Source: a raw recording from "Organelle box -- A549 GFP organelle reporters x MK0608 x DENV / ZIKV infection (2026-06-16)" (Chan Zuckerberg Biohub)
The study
Live A549 human lung adenocarcinoma cells, each well with one GFP organelle marker and one mCherry virus reporter, are filmed with or without dengue or Zika virus, and with MK-0608 (an inhibitor of viral genome replication) or its solvent DMSO.

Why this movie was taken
It is one of 16 fields of dengue infection with DMSO, for comparison with uninfected and MK-0608-treated wells; it was not chosen for what it shows. Top left: GFP-TOMM20 (mitochondrial outer membrane), maximum projection that may not span the whole cell depth. Top right: label-free phase, one plane. Bottom left: mCherry pAL40, a dengue infection sensor; from general knowledge, not the record, such sensors are anchored in the endoplasmic reticulum and move to the nucleus when cut by viral protease. Bottom right: merge, GFP green, mCherry magenta. Spinning-disk confocal, 0.353 µm per pixel. Only four frames, at 0, 6, 12 and 18 h after the first; filming began a few hours after virus was added, dose not given. Cells can move, divide or detach unseen between frames. Fixed contrast, gamma 0.7; the brightest parts can saturate. No correction for bleaching, drift or focus.
Question the movie was meant to answer (inferred; none is stated): do sensor distribution, mitochondrial network and cell shape or number change over 18 h in the dengue-infected, vehicle-treated well, and if so when and in which cells?

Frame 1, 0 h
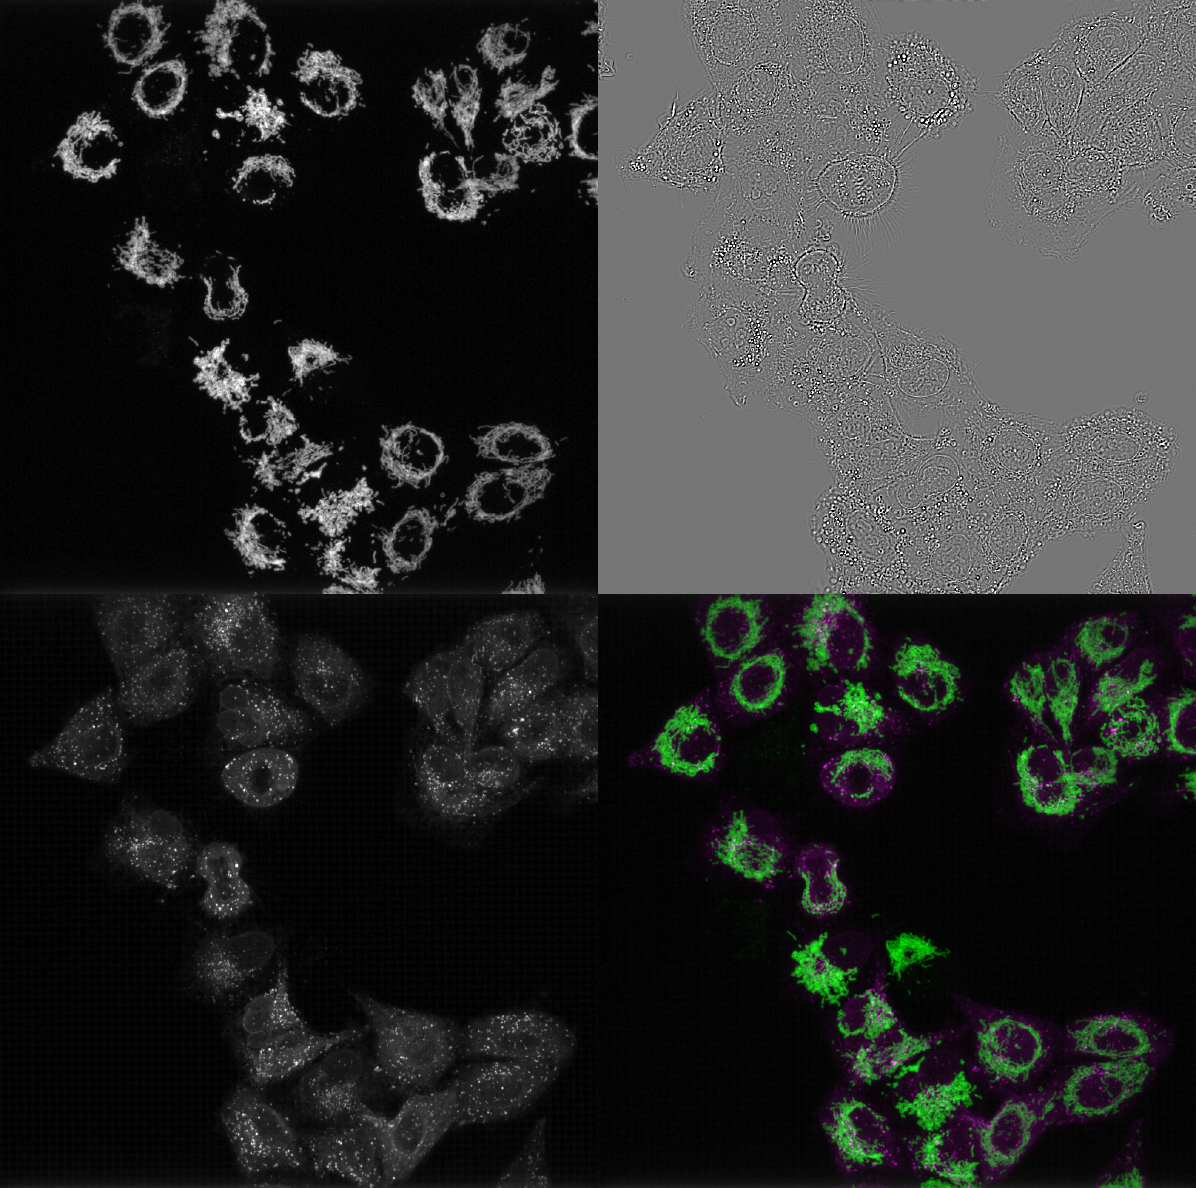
These are A549 lung carcinoma cells, growing in connected patches with open substrate between them. TOMM20, a receptor of the mitochondrial import machinery, marks the outer membrane of a network that makes ATP and also carries MAVS, the adaptor for RIG-I-like antiviral sensing. Dengue translates and replicates its RNA on remodelled ER, where its NS2B-NS3 protease cuts the viral polyprotein. If pAL40 works like similar sensors, that protease frees mCherry from the ER to enter the nucleus. With only DMSO present, replication is unrestrained, so the question is which cells convert the sensor, when, and what happens to their mitochondria.

The population now looks healthy and proliferating. One rounded cell, held by retraction fibres, has a sensor-free centre and is probably in mitosis; an hourglass-shaped neighbour is probably in cytokinesis. Most interphase cells keep long mitochondrial filaments around the nucleus or massed to one side of it. The sensor is diffuse in the cytoplasm with bright puncta, perhaps lysosomal mCherry or aggregates, and no nucleus is clearly enriched. Infection may have begun, but protease activity is not yet evident. At least one TOMM20-bright cell has almost no sensor, so it could be infected without reporting it.

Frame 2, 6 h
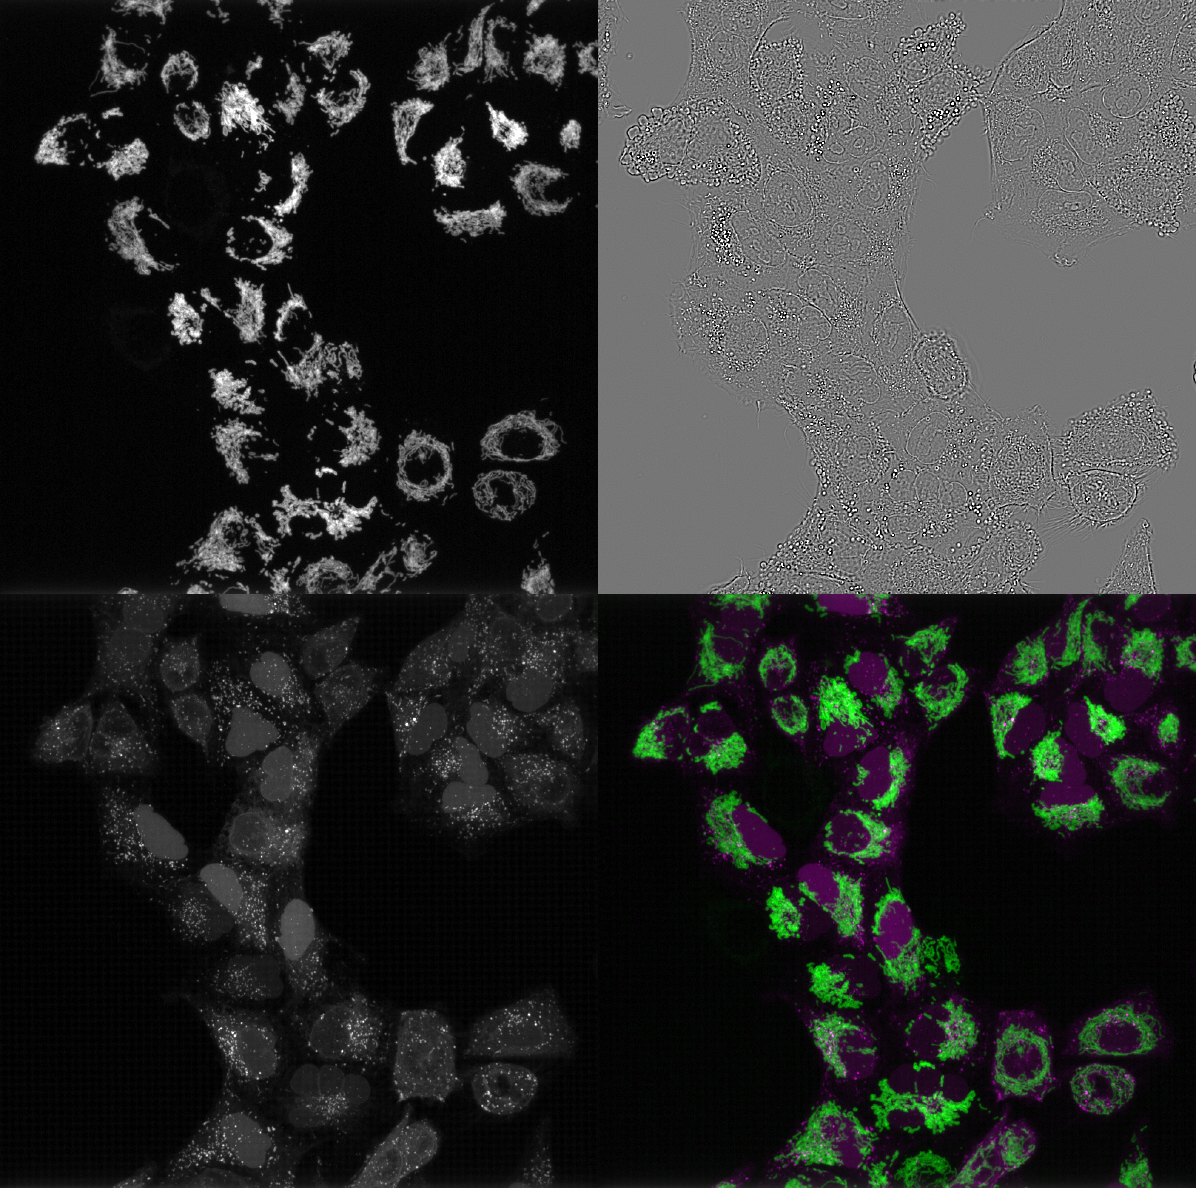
Dengue protease has probably become active across much of the population: about fifteen nuclei are now evenly filled with sensor, and several more faintly, where none was clearly enriched at 0 h. Smooth, intact nuclear outlines argue against mitotic mixing, so release of mCherry from its ER anchor followed by import fits best. Conversion is patchy. Strongly positive nuclei lie beside weak ones, and several closely apposed pairs, probably daughters of recent divisions, still have hazy cytoplasm and unenriched nuclei; these cells may be uninfected, at an earlier stage or low in sensor. One faintly filled nucleus near the bottom is already divided into about four lobes. Cytoplasmic puncta persist in converted cells, suggesting a pool the protease does not release.

In many converted cells, mitochondria lie in a dense mass or crescent on one side of the nucleus. Expanding viral ER membranes might push them aside, but unconverted pairs show the same layout, as did some cells at 0 h. Filaments remain, without general fragmentation. Division continues: at the outer edge of the lower patch one cell has rounded up around a sensor-free centre, probably in mitosis, and a sensor-poor cell beside the central strip has also rounded. The patches are more crowded and I see no clear cell death, so conversion precedes any obvious killing.

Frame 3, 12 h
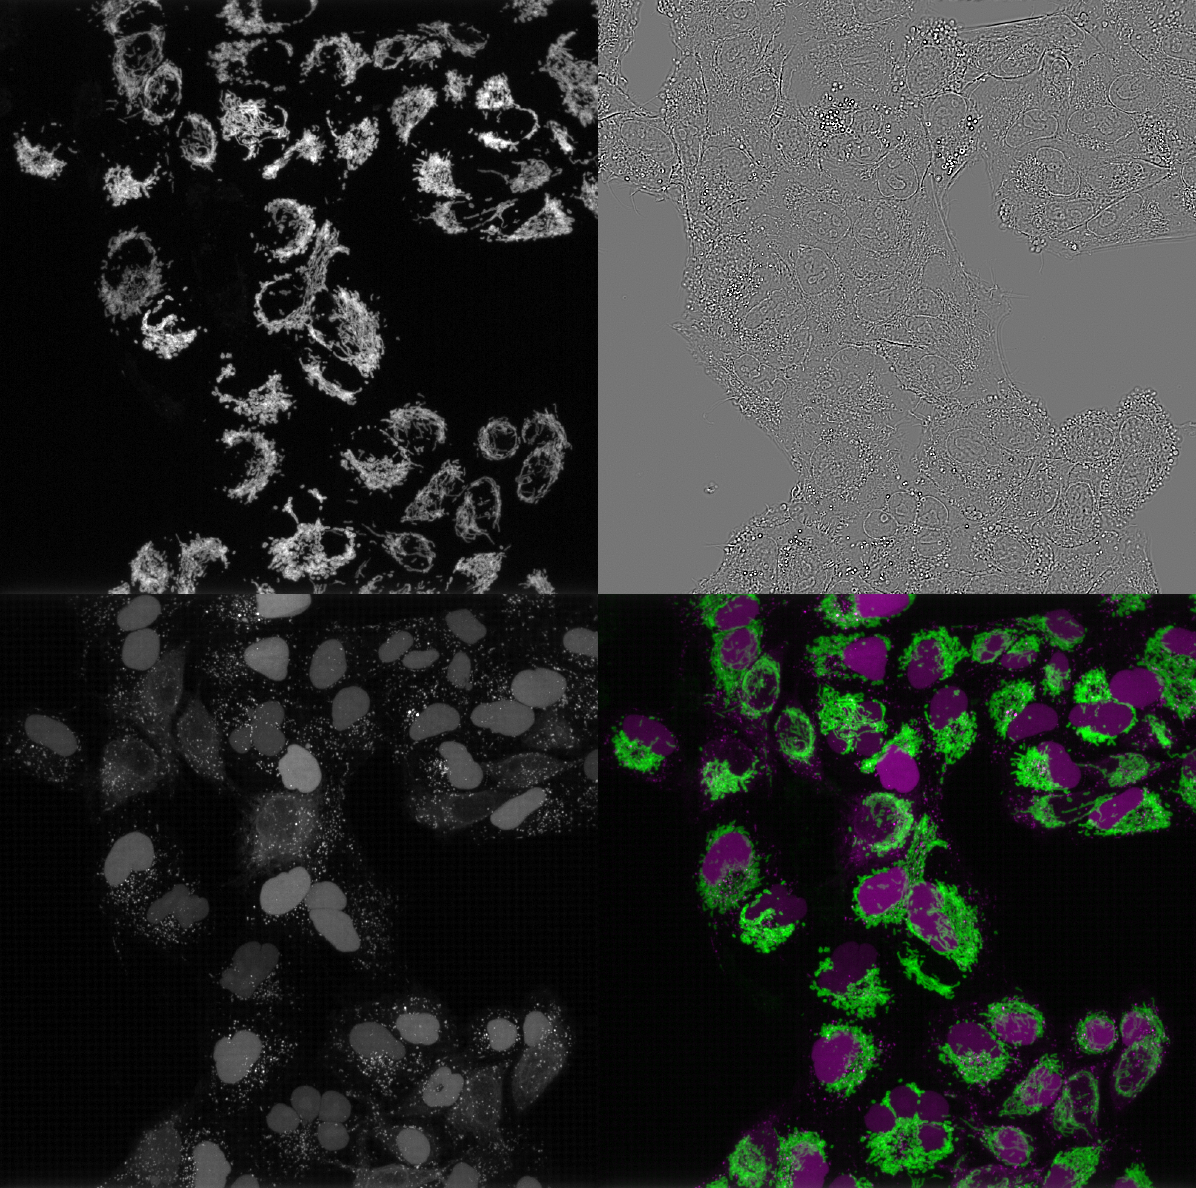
Sensor cleavage has spread to most scorable cells and gone further within them: more than thirty nuclei now hold mCherry, and many are brighter than any at 6 h. In the brightest, the cytoplasmic haze has largely gone, leaving puncta. Uninfected wells keep their haze at this time, so bleaching is not the explanation. The reciprocal shift supports release and nuclear import rather than simply more expression, probably as NS2B-NS3 accumulates. Cells with hazy cytoplasm and unenriched nuclei persist in the upper left, the centre and both right-hand patches, so infection remains asynchronous. The late patch edge is now more crowded, probably by division, and several nuclei there are positive.

Mitochondria do not respond uniformly. Some converted cells have short, thick rods, but a few cells had these at 0 h, before any conversion, and a strongly positive central group keeps long filaments. Others wrap mitochondria around a bright nucleus, which further weakens the suggestion that viral ER pushes them aside. The multilobed cell near the bottom remains only weakly positive; its nucleus was already lobed at 6 h, when barely filled, so strong conversion did not produce that shape. Abnormal mitosis is a likelier cause. Cells remain spread, with no clear death.

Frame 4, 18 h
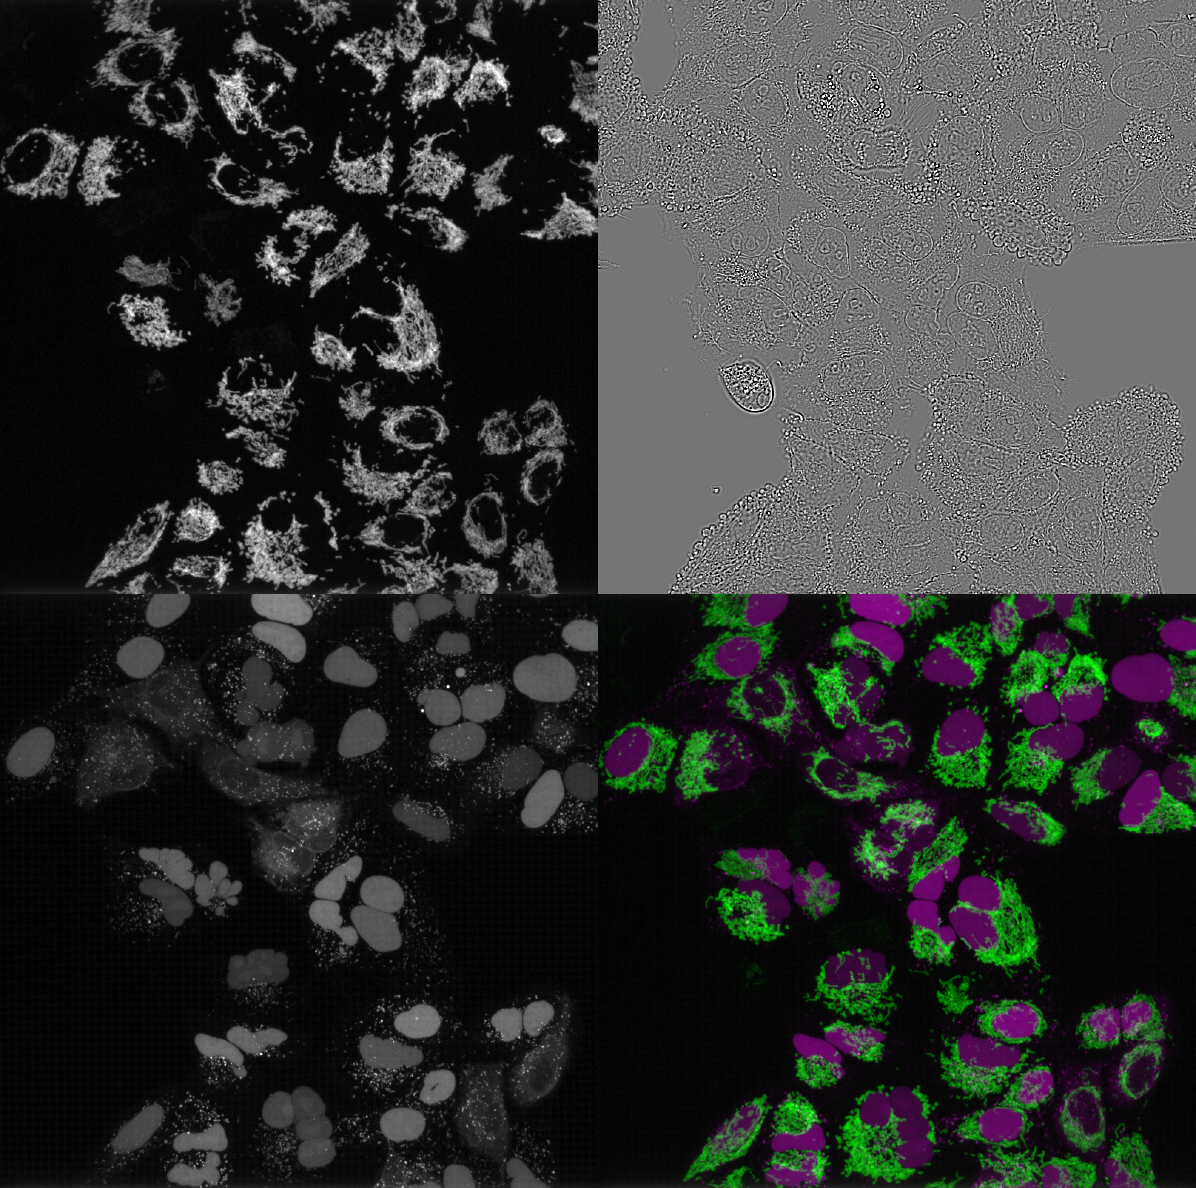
Dengue infection seems to be nearing a plateau: most nuclei hold cleaved sensor and brighten less than before, though a few weakly filled nuclei suggest late conversion continues. Cells with hazy cytoplasm in the upper left, centre and lower-right patch remain unconverted, so they may be uninfected, late or resistant. The central ones are now a touching pair, apparently after division.

Converted cells keep dividing too. One rounded cell above the centre has two separating plates, probably chromosomes in anaphase, and mCherry spread through its whole body, as expected once the nuclear envelope has broken down. Several single positive nuclei have been replaced by facing pairs, and the dim-TOMM20 cell on the left by two similarly dim cells, so mCherry probably re-enters nuclei after mitosis. Some daughter nuclei are indented, and one is a cluster of small lobes, suggesting faulty chromosome segregation; uninfected wells also contain lobed nuclei, so infection need not be the cause. The multilobed cell near the bottom persists with abundant mitochondria, against apoptotic fragmentation.

Mitochondria remain largely filamentous, without general collapse. One nearly unlabelled cell on the left margin has rounded up and a small unconverted cell in the upper right has become compact and granular; either could be dying. The knobbly border of a weakly converted cell at the upper patch edge is no clear sign of death, since healthy-looking cells had such borders at 6 h. Widespread killing has not begun by 18 h.

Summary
Dengue makes its proteins on the ER, where its NS2B-NS3 protease cuts the viral polyprotein. If pAL40 works like similar sensors [PMC9640912], the same protease frees mCherry to enter the nucleus. At 0 h the A549 cells held the sensor in a cytoplasmic haze with puncta, and no nucleus was clearly enriched. By 6 h about fifteen nuclei had filled. By 12 h more than thirty had, many of them brighter, and the haze had faded in the strongest cells, as expected if existing sensor was being released. At 18 h most nuclei were positive, but hazy, unconverted cells remained in the upper left, the centre and the lower-right patch. Conversion was thus asynchronous, probably reflecting differences in infection time, viral load or sensor level.

The population became more crowded. At 18 h a converted cell was apparently caught in anaphase with mCherry throughout its body, and paired positive nuclei suggest that others had divided. TOMM20-labelled networks stayed largely filamentous, varying from perinuclear rings to one-sided masses. Dengue protease activity therefore seems to rise well before general mitochondrial collapse or widespread death.

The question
The movie answers the question partly. Sensor distribution clearly changes: conversion starts between 0 and 6 h in scattered cells, spreads by 12 h and includes most scorable cells by 18 h, with unconverted neighbours at every time. Cytoplasmic haze fell about threefold over 18 h, whereas in two uninfected fields it did not fall and no comparable wave of nuclear filling occurred, so the change depends on infection rather than on bleaching or imaging. In two fields of the one MK-0608 well examined, filling was scarce or faint at 6 h yet widespread by 18 h, so the inhibitor seems to delay conversion rather than prevent it; input viral RNA or incomplete inhibition could explain this. Mitochondria show no consistent change tied to conversion. One-sided masses and short rods were already present at 0 h and occur in uninfected cells, although dengue protease can cleave mitofusins and impair mitochondrial fusion in A549 cells [PMC4696832]. Cell number rises, with no widespread rounding or loss; one rounded and one compact cell at 18 h are ambiguous. Six-hour gaps prevent reliable tracking, and each condition is a single well.

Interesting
1. Many converted nuclei at 18 h are indented or lobed, often in facing pairs. Some nuclei were already lobed at 0 h, before conversion, and lobed nuclei also occur in an uninfected field, so nuclear mCherry may simply make an A549 trait conspicuous. I am confident of the shapes but not that infection makes them commoner. Score lobed nuclei blind with a DNA marker in all conditions, filmed every few minutes.

2. A minority of cells keep hazy sensor and unenriched nuclei beside strongly converted neighbours through 18 h. Interferon protection, late infection or poor cleavage are possible. I am fairly sure such cells persist, but not that the same individuals do. Stain for NS3, double-stranded RNA and an interferon-induced protein, and repeat with JAK inhibition.

3. Puncta remain after the cytoplasmic haze fades, and uninfected cells have them too, so infection does not create them. They may be mCherry in lysosomes, where some red fluorescent proteins accumulate [PMC10085801], or sensor aggregates the protease cannot reach. Their persistence is clear; their identity is a guess. Test with lysosome and ER markers and a non-cleavable sensor.

